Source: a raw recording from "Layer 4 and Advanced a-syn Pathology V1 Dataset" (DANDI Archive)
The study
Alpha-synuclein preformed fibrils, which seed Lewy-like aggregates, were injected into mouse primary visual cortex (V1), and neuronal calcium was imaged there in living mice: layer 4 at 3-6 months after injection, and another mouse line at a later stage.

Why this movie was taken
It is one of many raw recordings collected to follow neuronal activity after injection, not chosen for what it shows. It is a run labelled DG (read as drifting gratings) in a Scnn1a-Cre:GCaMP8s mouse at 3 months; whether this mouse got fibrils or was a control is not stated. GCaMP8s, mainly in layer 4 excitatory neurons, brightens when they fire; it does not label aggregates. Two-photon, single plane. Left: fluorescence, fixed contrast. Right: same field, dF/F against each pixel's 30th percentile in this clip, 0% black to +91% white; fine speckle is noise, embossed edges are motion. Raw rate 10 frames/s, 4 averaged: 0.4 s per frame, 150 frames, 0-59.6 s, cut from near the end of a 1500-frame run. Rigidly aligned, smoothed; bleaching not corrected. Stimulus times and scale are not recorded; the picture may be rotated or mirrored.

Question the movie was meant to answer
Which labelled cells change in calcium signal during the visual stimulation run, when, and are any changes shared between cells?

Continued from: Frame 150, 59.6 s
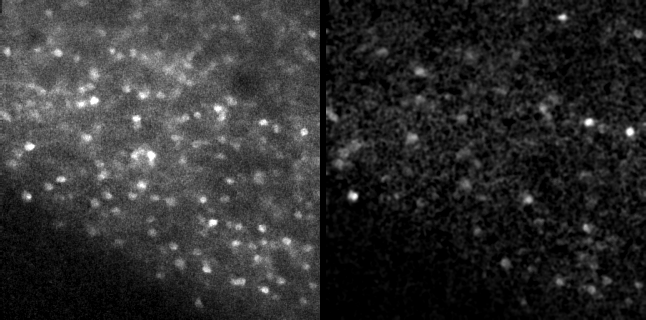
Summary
Layer 4 excitatory neurons of V1 receive thalamic visual input, amplify it through local circuits under inhibitory control, and pass it mainly to layer 2/3. Firing admits calcium, which GCaMP8s reports. Over this minute activity stayed mostly sparse, passing between small sets of neurons. Three neighbours and a distant cell were raised together by 9.6 s, and four spaced cells brightened strongly within one step at about 16.4 s. About eight vessel-side neurons were prominent at 24.0–24.4 s, another group there rose from 36.4 s, and about ten cells across the field were raised by 46.0 s. A local pair jumped at 54.8 s, and a widely spaced set rose at 58.8–59.6 s. Members usually faded at different times, some within a second and others after several, probably because shared input was shaped by each cell's own drive, firing and adaptation. A broad haze between somata rose and fell irregularly, reaching about 13% above and 15% below its baseline. The dark vessel gap followed it by nearly the same fraction, so much of it is out-of-focus light or whole-field brightness; shared drive or arousal may contribute, and so may movement.

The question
The movie answers this partly. It clearly shows which labelled cells change and when: dozens do at some point, though only a few to about a dozen are strongly raised at once. Some changes are shared: the number of active cells varies more than it would if the cells were independent, and onsets cluster more. Single events are less certain. The step at 16.4 s, when about seven cells rise, is the best case, but only just exceeds chance; the groups at 24.4 s and 46.0 s build up over one to two seconds, and the pair at 54.8 s could be coincidence. Sharing is incomplete, since onsets can be staggered, durations differ and neighbours trade the lead. At 12.0 s one long-active neuron is very bright while the haze is low, so cell and haze signals are partly separable. Without stimulus times, grating responses cannot be told from spontaneous activity, and any effect of fibrils cannot be judged.

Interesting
First, the vessel-side set raised at 24.4–25.2 s largely returns at about 46 s, with more overlap than chance predicts, whereas the set at 59.6 s is mostly different. These cells may form a recurring ensemble with similar tuning or mutual connections. The recurrence is fairly sure, but its meaning is not. Cross-correlating the full 1500-frame run against shuffled traces and stimulus times would test it.

Second, the strong responder at 12.0 s stayed raised for about 6 s, sinking and rebounding at 13.6 s, and joined the responses from 16.4 s and 36.0 s. Rebounds make repeated firing likelier than slow clearance; unusual excitability is possible. Spike inference, targeted electrophysiology and aggregate staining of the same cell could separate these.

Third, lows of the haze came at irregular intervals, some within about 2 s, with no repeating period. This argues against a fixed cycle but does not show arousal, because the vessel gap changes too and focus shifts or brightness changes could mimic it. Pupil and running records, plus a calcium-independent reference fluorophore, would help.

